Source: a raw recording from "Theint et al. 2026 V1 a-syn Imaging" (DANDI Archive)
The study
The authors inject primary visual cortex (V1) of Thy1-jRGECO1a mice with alpha-synuclein pre-formed fibrils, which seed aggregates, or a control solution, and image the awake mice through a cranial window over the following months, to ask how cortical alpha-synuclein pathology affects spontaneous and visually evoked activity.

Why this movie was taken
It is one of many recordings; here an awake, head-fixed mouse views drifting gratings 4 months after injection. The file does not say whether it got fibrils or control. Upper layers of V1, depth not given. Left: jRGECO1a fluorescence, a red calcium indicator that brightens when neurons and their processes fire; it does not report aggregates. Right: same field, dF/F against each pixel's 30th percentile in the clip, black 0% to white +72%; faint flickering grain is photon noise. By protocol, gratings in one of 8 directions last 1 s with 3 s of gray between; onsets and directions are not in the file. Excerpt of 59.6 s, 150 frames, 0.4 s apart, each averaging 4 raw frames (10 Hz), so fast events are blurred. 1.1 µm per pixel. Frames were rigidly aligned; motion in depth remains; bleaching is uncorrected.

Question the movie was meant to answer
Which cells or processes in V1 change fluorescence while gratings are shown, when, and how strongly?

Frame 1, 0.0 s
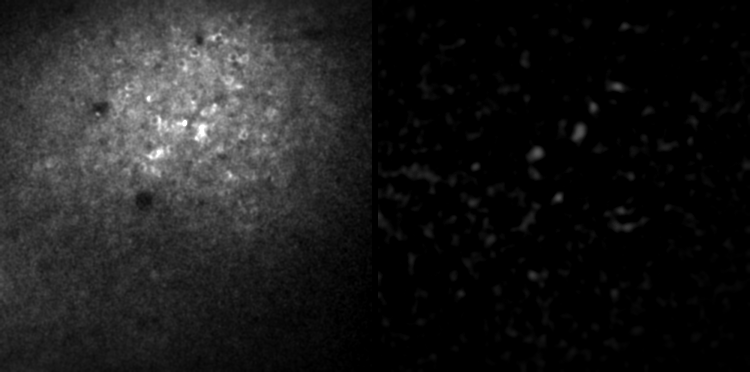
This is a patch of upper-layer visual cortex in an awake mouse, where pyramidal neurons receive visual input relayed through the thalamus and from neighbouring cortical cells. In Thy1 lines, expression is mainly in excitatory neurons, so inhibitory cells and glia are probably largely unseen. Spikes open voltage-gated calcium channels, and calcium binding brightens jRGECO1a, which then fades over some hundreds of milliseconds as calcium is cleared. Many V1 neurons prefer particular grating directions, so each stimulus should recruit only a subset; locomotion and arousal also alter their firing. The wider study asks whether seeded alpha-synuclein pathology disturbs this balance, but this animal's treatment is unknown.

Somata appear as small rings around darker centres, as expected for an indicator largely excluded from the nucleus, set in a diffuse haze of dendrites and axons. The round dark gaps are probably blood vessels seen end-on. The network is now mostly quiet: only a few soma-sized spots in the well-labelled region stand modestly above their baselines, roughly 20–30%, while the neuropil shows no general rise. These cells probably fired just before or during this frame, but nothing here links them to a grating. Bright resting cells need not be active, since expression level also sets brightness.

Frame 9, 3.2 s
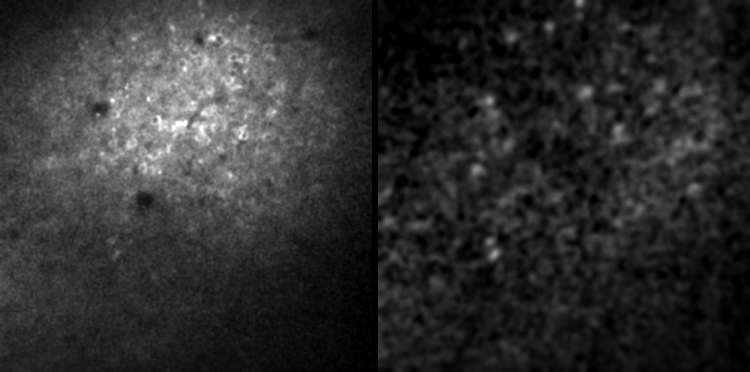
The local network moves from near-silence into scattered firing and then changes abruptly to a different set of cells. The cells active at the start were back at baseline by 0.8 s; at 1.6 s several separate somata brightened within one 0.4 s sample. One of them, deep in the well-labelled region, rose to about half above baseline, was still up at 2.0 s, brightened again at 2.8 s and had faded by 3.2 s. In V1 of Thy1-jRGECO1a mice the indicator falls by half within about 0.11–0.18 s [PMC6181368], so this cell must have fired repeatedly. A small cluster on the right joined at 2.8 s.

At 3.2 s a dimmer, mostly different set appears across the field, over a neuropil rise of about 10% that is clearest on the right and reaches poorly labelled tissue. In mouse V1, neuropil answers gratings more reliably than somata do [PMC5519560], so a grating may have begun near 3 s. One such change cannot show it, and arousal would look similar. The dark vessels hold their place and contrast, so motion in depth is not needed to explain the rise.

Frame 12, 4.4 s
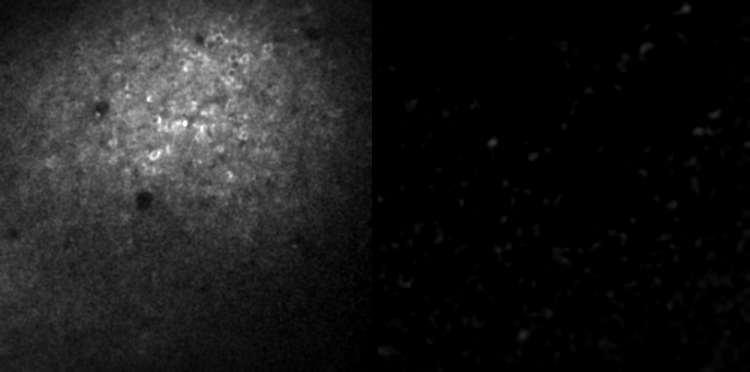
The patch sinks from a raised state to below baseline within a second, probably because a shared input stops. At 3.6 s neuropil is still about 9% up, and one soma beside the upper-left vessel stands out with a few others around it. Neuropil is near baseline at 4.0 s and about 7% below it at 4.4 s, when almost no soma is left. The indicator halves in under 0.2 s, so calcium clearance can follow a loss of firing this quickly.

A ring-shaped soma above the lower-left vessel looks crisp at 4.0–4.4 s although it is barely above its own baseline; the haze around it has dimmed, which raises its contrast. The end-on vessels and the branched dark shadow among the cells stay as sharp and as dark as before, so the tissue need not have moved.

A fall to below the usual level suggests that ongoing input was briefly withdrawn or inhibited, perhaps after a grating ended. A global change in brightness cannot be excluded.

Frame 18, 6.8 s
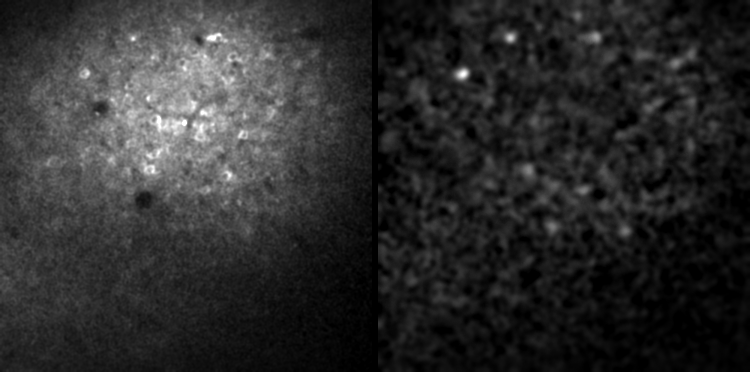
One neuron now fires strongly, and others follow one by one, so activity is sparse and staggered. After the field fell to about 12% below baseline at 4.8 s, a soma beside the lower end-on vessel jumped within one sample at 5.6 s to at least the +72% ceiling. It stayed there at 6.0 s, had lost nearly half of that by 6.4 s and is now a faint ring. The fall takes more than a second, much longer than the indicator needs to decay, so the burst probably tapered off over several spikes. A second small spot peaked at 6.4 s, and a ring-shaped soma near the upper-left vessel lit up at 6.8 s.

These cells hold position and the vessels stay sharp, so motion explains them poorly. Neuropil meanwhile climbs to about 10% above baseline.

The onsets are spread over more than a second, and none of these cells belonged to the set seen at 3.2–3.6 s. That looks more like firing between stimuli, spontaneous or arousal-linked, than a common visual response, although delayed responses remain possible.

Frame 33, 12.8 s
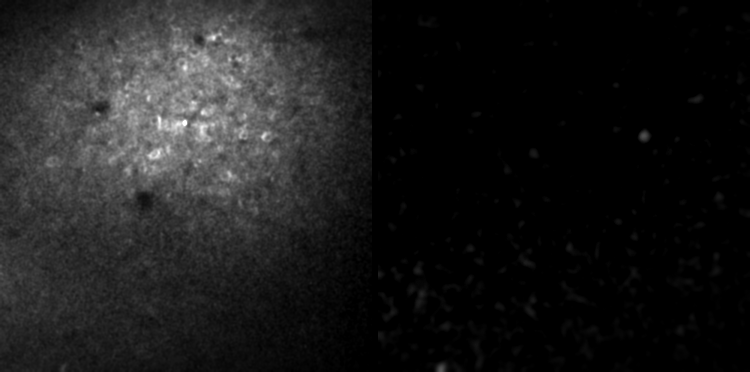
The network twice changes its active cells within one sample, 4 s apart, as the stimulus cycle would predict. At 7.2 s the soma that lit near the upper-left vessel at 6.8 s drops out; neuropil rises 15–20%, even where labelling is poor, and other somata light up, the brightest beside the upper-left vessel and below the lower-left one. That set is nearly gone by 8.0 s. From 9.2 to 10.8 s separated somata fire over a renewed lift, changing from sample to sample and increasingly on the side away from the end-on vessels.

At 11.2 s the set changes again: a soma below and right of the top vessel goes to the ceiling, holds it at 11.6 s and dims at 12.0 s, as firing through a 1 s grating would look. With the change at 3.2 s, this makes gratings starting near 3 s of each 4 s cycle the best explanation; firing between them would belong to the gray periods.

By 12.8 s neuropil is about 7% below baseline with vessels unchanged, so input probably dropped after the grating. One soma right of centre, at the ceiling at 12.4 s, is fading there.

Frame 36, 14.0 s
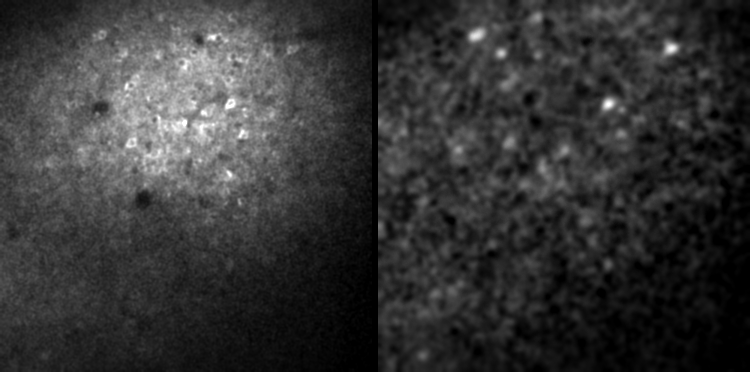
The patch recovers from its low after the last likely grating and recruits a sparse set of neurons in the gray period. By 13.2 s weak signal has returned even to poorly labelled tissue. The vessels and the branched shadow keep their place and darkness, so returning input to the neuropil explains this better than refocusing.

A few somata stood out at 13.2 s, and most had faded by 13.6 s, as brief firing would look with an indicator that halves in under 0.2 s. At 14.0 s three well-separated somata approach the display ceiling while all landmarks hold position. One was already faintly raised at 13.6 s, suggesting a building burst. Neuropil has reached about 15% above baseline, consistent with shared input.

If gratings start near 3 s of each cycle, this firing comes about two seconds after one ended. Only one of the three cells had also lit at 11.2 s. Spontaneous or arousal-linked firing, or release from suppression by the grating, is therefore likelier than direct visual drive.

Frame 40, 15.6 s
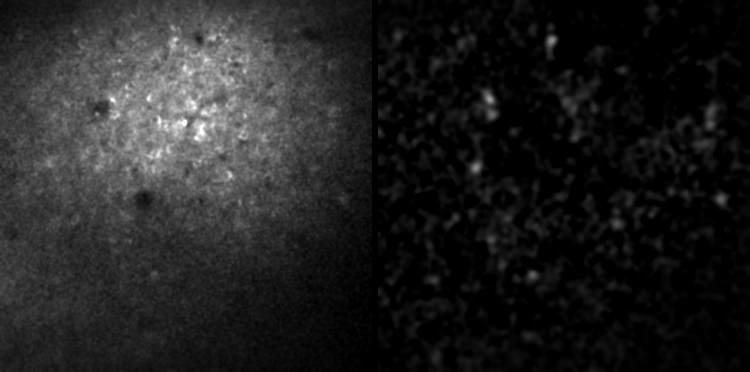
Gray-period firing peaks and is then replaced, within one sample, by other cells. At 14.4 s two more somata, between and beside the left-hand vessels, reach the display ceiling, and neuropil rises to about 22% above baseline, its highest so far in the well-labelled region. Vessels and rings stay in place, so extra neurons probably joined the earlier ones. The two left-hand cells dim by 14.8 s but remain visible. The far-right cell of the 14.0 s group falls by about a third at 14.4 s and half again at 14.8 s. In other V1 recordings with this indicator, fluorescence halves in under 0.2 s [PMC6181368], so calcium clearance is fast enough for all of these falls.

At 15.2 s those cells are gone, and a pair of spots beside the upper-left vessel and one far to the right appear, including the soma that lit beside that vessel at 7.2 s. This is the fourth such change at 4 s spacing, and the vessels and branched shadow do not alter, so a grating driving its own subset explains it better than a shift in depth. By 15.6 s neuropil is back near baseline while the pair persists.

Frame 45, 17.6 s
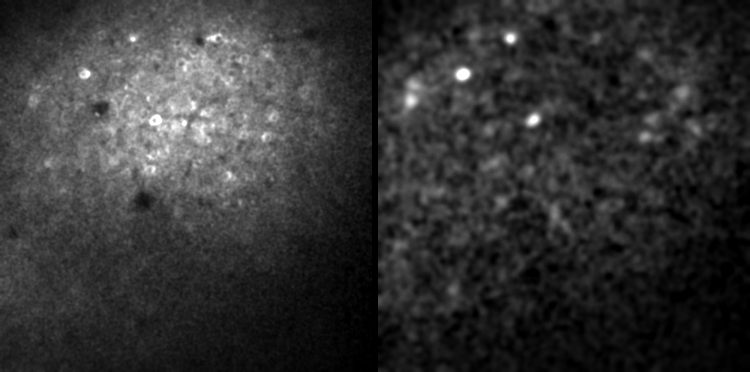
One neuron fires alone in an otherwise dim patch, then others join it, so its burst precedes the wider recruitment. Through 16.4 s the field sinks to about 8% below baseline, as after the earlier gratings; the vessels do not change, so a withdrawal of input explains this better than displacement. At 16.8 s a soma above the upper-left vessel brightens sharply with no field-wide lift, which argues for its own spiking. It reaches the display ceiling by 17.2 s and stays there. An indicator that halves in under 0.2 s can hold such a level only with repeated spikes.

At 17.6 s two more cells jump to the ceiling within one sample: a small one near the top and a central ring-shaped soma whose dark centre is probably its nucleus. Weaker cells brighten toward both sides, and neuropil rises about 13%.

The first cell and the small top cell also fired at 6.4–6.8 s, in the gap before another grating. Here too they fire about two seconds after the likely onset near 15 s, so they may belong to neurons that are active mainly when no grating is shown.

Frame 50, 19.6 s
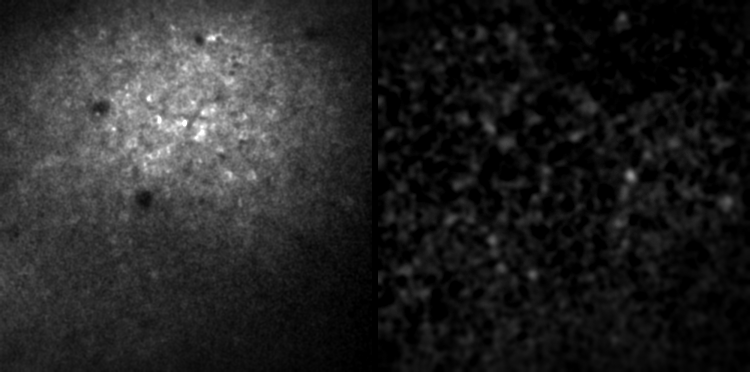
The gray-period bout broadens and then stops about when the next grating is due. The soma above the upper-left vessel, which fired first, fades stepwise from 17.6 to 18.8 s; this is much slower than the indicator's own decay, so its firing probably tapered off. A ring-shaped soma to the right of centre takes the opposite course, faint at 17.6 s, bright at 18.0 s and near the ceiling by 18.4 s, so it joined late.

The central ring dims at 18.0 s, returns to the ceiling at 18.4 s, and alone remains strong at 18.8 s; the small top cell dips with it. The indicator is fast enough to show such pauses. A chain of crisp rings near the lower-left vessel lights at 18.0 s and mostly fades, probably a brief recruitment, because the vessels stay unchanged.

By 19.2 s all these cells are gone, while neuropil is still up 7–10% and only faint, different spots remain. A grating near 19 s whose direction suits few somata here would look like this. By 19.6 s neuropil in the well-labelled region is close to baseline.

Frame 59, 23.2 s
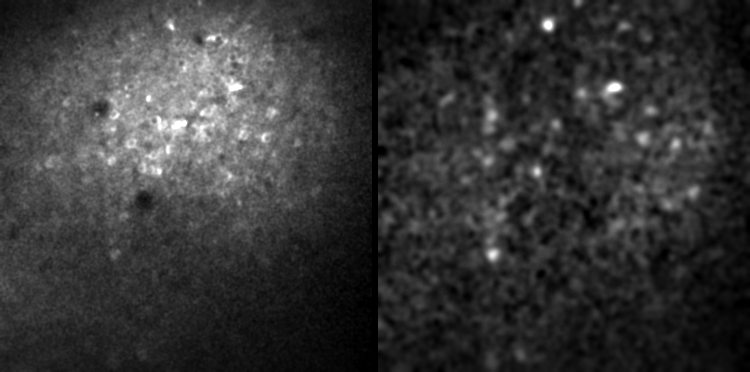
The patch drops to a low after the last likely grating, fires in the gap, and then switches to a strong new set of cells. By 20.8 s almost all tissue is below baseline, by about 10%, including poorly labelled areas. Vessels and rings look the same, so a loss of shared input is likelier than displacement, though it does not show that every cell is silent.

At 21.6 s one soma low in the labelled region stands out alone, at the site of the cell that fired at 1.6–2.0 s. By 22.0 s a neighbour joins it and neuropil lifts. A soma further right builds from 22.0 s to the ceiling at 22.4 s, holds it at 22.8 s and is dimmer at 23.2 s, as a burst followed by clearance would look.

At 23.2 s, within one sample, neuropil doubles its rise and other cells dominate: one near the top edge, one below and right of the top vessel and one below the lower-left vessel. The second is the soma that held the ceiling at 11.2–11.6 s, three trials earlier, and it stayed silent in the trials between. A grating near 23 s, close to this cell's preference, is the best explanation.

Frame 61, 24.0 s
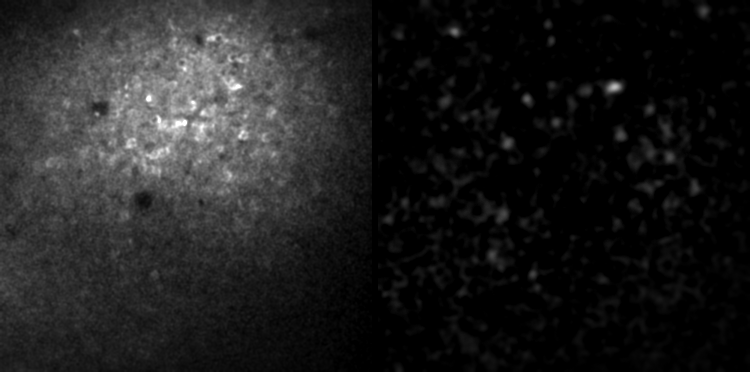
The grating response dies away in an order set by how long each cell keeps firing. From 23.2 to 23.6 s neuropil starts to sink and the soma below the lower-left vessel dims sharply, as do several weaker cells, so their firing has probably stopped. The soma below and to the right of the top vessel instead holds the ceiling through 23.6 s and is still the strongest cell, though dimmer, at 24.0 s. It therefore fired for about a second, the length of a grating.

The top-edge cell is also at the ceiling at 23.6 s but nearly gone 0.4 s later. That is two to four half-decays of the indicator in V1 of this kind of mouse [PMC6181368], so an abrupt end of firing is enough to explain it. Neuropil returns to baseline at the same time, and the vessels keep their place and contrast.

Similar falls followed the changes near 3, 7, 11, 15 and 19 s. They recur at the stimulus interval and so probably mark the end of each grating.

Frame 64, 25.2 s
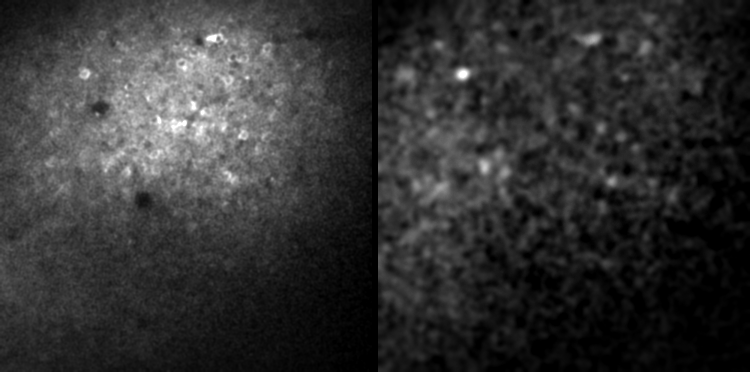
The patch passes through its usual low after a grating and then recovers, with two neurons standing out in the gap. At 24.4 s nearly everything lies about 8% below baseline, including the soma below and to the right of the top vessel, whose calcium has now been cleared. The vessels and the branched shadow are unchanged, so withdrawal of shared input is the simpler explanation.

By 24.8 s neuropil signal is back, and a soma low in the labelled region brightens, then dims somewhat by 25.2 s while the surrounding haze keeps rising. That opposite course suggests a brief burst. At 25.2 s a ring-shaped soma above the upper-left vessel jumps to the ceiling within one sample. It sits at the site of the cell that led the bout at 16.8 s and also fired at 6.8 s. All three bursts fall between the likely gratings.

The broad lift is strongest on the left and reaches poorly labelled tissue, as input shared by many dendrites and axons could do. It begins well before the next grating is due near 27 s, so ongoing network activity or arousal explains it better than visual drive.

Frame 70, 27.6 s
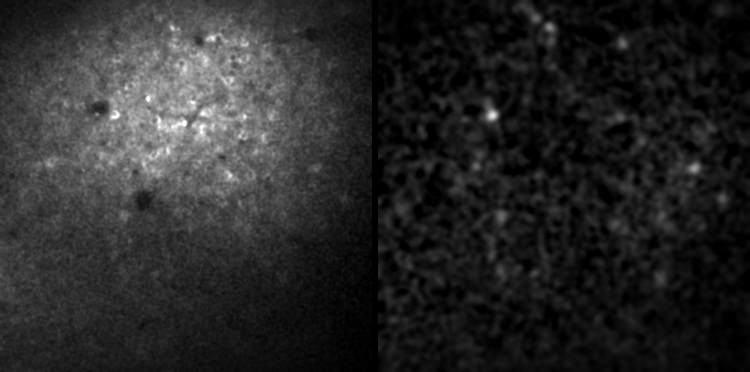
The patch changes from a relay of individually active neurons to a set that appears together. As neuropil falls from 25.2 to 26.0 s, a soma on the right brightens and another, lower in the labelled region, flares at 25.6 s, dips, reaches the ceiling at 26.4 s and is still bright at 26.8 s, suggesting renewed spiking. The cell above the upper-left vessel is at the ceiling at 25.6 s and nearly gone by 26.0 s, and a different cell to its left appears only at 26.8 s. With an indicator that halves in under 0.2 s [PMC6181368], single samples like these can be real bursts.

At 27.2 s the ring-shaped soma beside the upper-left vessel jumps to the ceiling, with weaker cells near the top vessel and down the left side, and it is little dimmer at 27.6 s. It lit the same way at 7.2 and 15.2 s, on the 4 s grid, so a grating near 27 s probably drives it. The vessels and the branched, probably capillary, shadow stay in place, so a change in depth is not needed.

Staggered firing thus fills the gap, while the onset at 27.2 s is shared.

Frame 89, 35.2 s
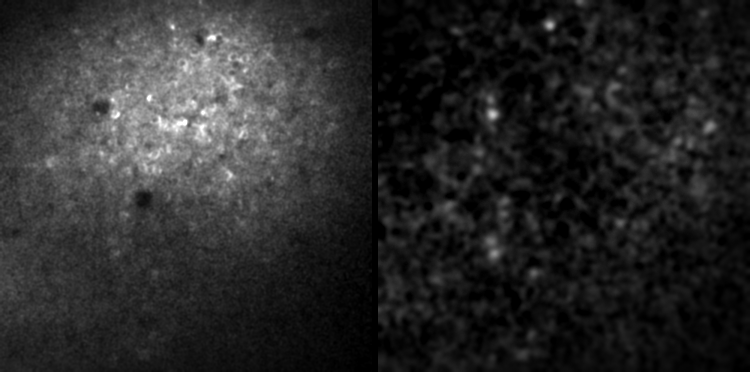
The patch alternates between gap firing and brief sets that appear with the 4 s cycle. Neuropil dips about 6% below baseline at 28.4 s. At 30.0 s two widely separated somata, one left of the upper-left vessel and one at the right of the labelled region, reach the display ceiling over a broad lift. Both are dark at 31.2 s, when a soma low in poorly labelled tissue stands out and few others do, as a grating that suits few cells here would look.

After another low at 32.4 s, neuropil jumps to 12% above baseline at 32.8 s and the right-hand soma lights again in place, probably through renewed spiking. By 34.0 s it has faded, and cells above and beside the upper-left vessel and near the centre dominate. Both lifts fall between likely gratings, so they probably reflect ongoing activity or arousal.

At 35.2 s that set is replaced within one sample by the ring beside the upper-left vessel and spots near the top, cells that also lit at 27.2 s. The vessels and central shadow do not change, so shared recruitment by a grating near 35 s explains them better than a revisited depth.

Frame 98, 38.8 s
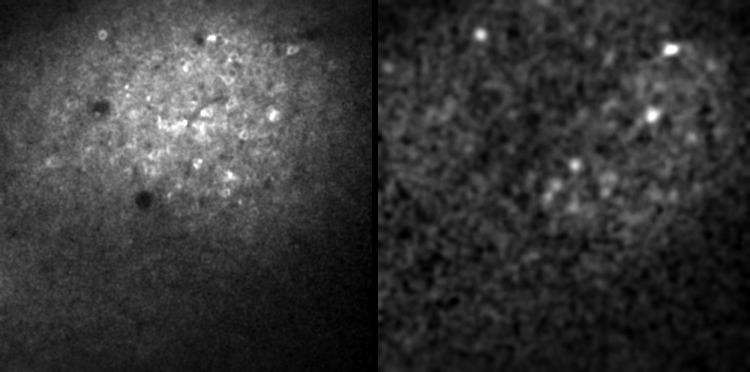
The patch falls into the low that follows a grating and then recruits neurons along its right side. At 36.0–36.4 s most tissue is about 5% below baseline, even where labelling is poor, while a soma left of and below the upper-left vessel stands out. At 37.2 s the ring above that vessel, already seen firing in earlier gaps, reaches nearly +70% in one sample and has largely faded 0.4 s later, as one short burst would.

A right-hand soma shows separate bursts: it is raised at 37.6 s, back near baseline at 38.0 s, bright again at 38.4 s and at the ceiling by 38.8 s, all without moving. A top-right cell jumps to the ceiling in one sample, and a soma low in the labelled region joins. The ring near the top left also strengthens. Vessels stay sharp throughout, so these are probably real bursts.

Neuropil rises to about 15% by 38.8 s. It starts well before the next grating is due near 39 s, and the cells are ones seen in earlier gaps, including the top-left and top-right rings of 14.0 s. Spontaneous or arousal-linked firing is therefore likelier than visual drive.

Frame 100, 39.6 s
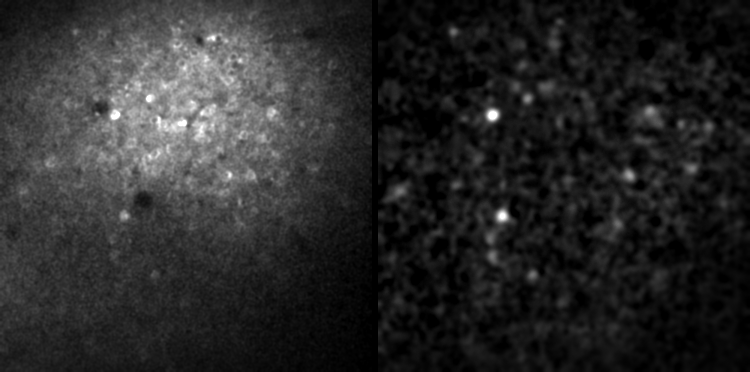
A grating probably takes over the patch here, replacing the cells that were firing on the right. At 39.2 s, within one sample, somata beside the upper-left vessel and below the lower-left one jump to the ceiling, and both hold it at 39.6 s. The right-hand soma meanwhile fades stepwise, the top-right cell drops to little more than half and then further, and the top-left ring and the soma low in the labelled region go dark. An indicator that halves in under 0.2 s [PMC6181368] allows all of these falls once firing stops. The vessels and branched shadow stay as they were, so movement of the tissue is not needed.

The same two left-hand somata lit together at 7.2 s, exactly 32 s earlier. Eight directions shown at 4 s intervals in a fixed order would repeat every 32 s, so this match suggests that the pair prefers one direction. The first cell also answers other trials more weakly, so it is probably more broadly tuned.

Neuropil is about 14% up at 39.2 s, continuing the gap's lift, and falls to 6% by 39.6 s.

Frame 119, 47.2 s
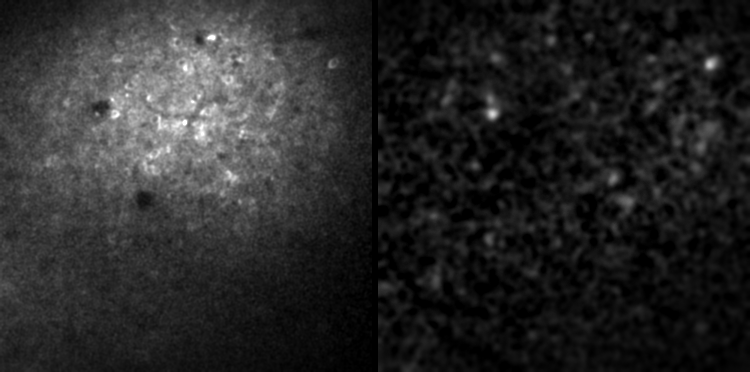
The patch passes through two stimulus cycles, with one population firing in the gaps and another during the gratings. After a low of about −10% at 40.4 s, neuropil lifts 15% by 41.6 s, with several right-hand somata bright. A top-left soma then holds the ceiling at 42.0–42.8 s, while neuropil is nearly flat, so its own spiking is likely.

At 43.2 s the set switches: the soma below and right of the top vessel goes to the ceiling until 44.0 s, with a cell in dim tissue below the lower-left vessel. Both lit together at 23.2 s, and both also brightened at 11.2 s, 32 s earlier, as a fixed order of eight directions would repeat.

In the next gap, at 44.8 s, several well-separated somata are strong with neuropil only about 5% up, among them the right-hand soma of 38.8 s and the ring above the upper-left vessel. A ring low in the labelled region follows at 46.0 s, and a neighbour at 46.8 s.

At 47.2 s they give way to a top-right ring and the ring beside the upper-left vessel. Vessels do not change, so a grating near 47 s explains this better than refocusing.

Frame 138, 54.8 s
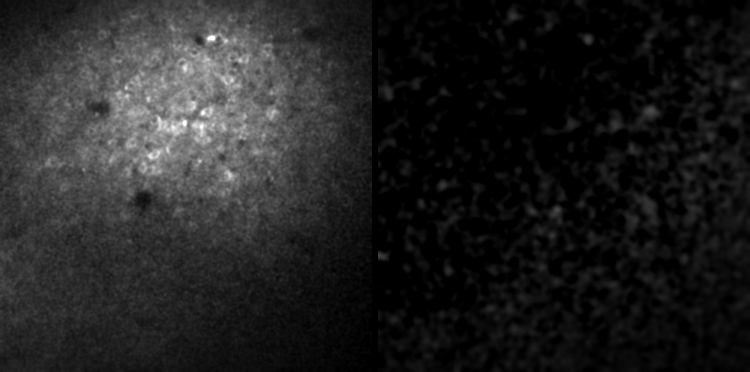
The patch again alternates between gap firing and a grating period, and this grating recruits few somata. In the gap at 48.4 s a compact soma above and right of the upper-left vessel and a ring left of and below it are near or at the display ceiling. Both probably fired; the neuropil raised around them on the left suggests local input there.

At 51.2 s, on the 4 s grid, neuropil lifts 10–12% across the field, including poorly labelled tissue, but no soma is strong. The trial 32 s earlier, at 19.2 s, also raised neuropil with only faint somata, as expected if the same direction returned and suits few cells in this patch.

The field then dips slightly below baseline at 52.4 s, when only a soma near the top right of the labelled region and a small central-left group stand out. At 53.2 s the ring above the upper-left vessel goes well past the ceiling over almost flat neuropil, another of its bursts between gratings. By 53.6 s cells around the top vessel and below centre join over a 9% lift.

All have dimmed sharply by 54.4–54.8 s, when neuropil passes through another low.

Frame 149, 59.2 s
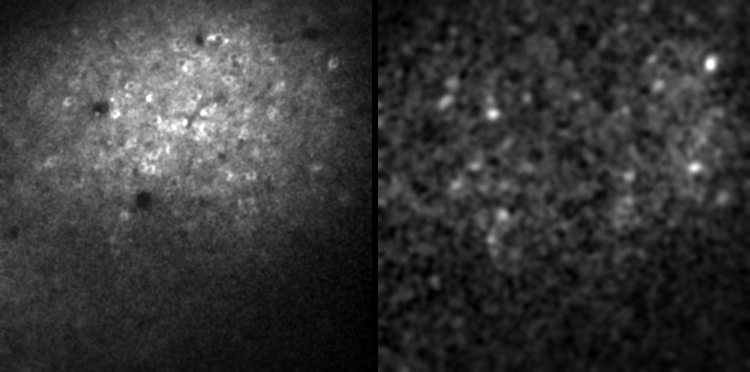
Two further stimulus cycles end the clip's main activity, each with its own set of cells. At 55.2 s neuropil rises 10% in one sample and somata near the top edge, below and right of the top vessel, beside the upper-left vessel and below the lower-left one light together. Most of this group lit at 23.2 s, 32 s earlier, so the same direction has probably returned. The first two hold the ceiling at 55.6 s. The field then falls 6–8% below baseline by 56.0–56.4 s.

In the gap a soma low in the labelled region reaches the ceiling at 57.2 s, a central-left ring rises modestly at 57.6 s, and a soma above the lower-left vessel reaches the ceiling at 58.8 s, each with little neuropil change, which argues for individual firing.

At 59.2 s neuropil rises about 15% and the top-right ring, the ring beside the upper-left vessel and a far-right soma brighten together. The two rings also lit together at 47.2 s, three trials earlier, and the central shadow barely differs, so joint drive by a grating is better supported than a revisited depth.

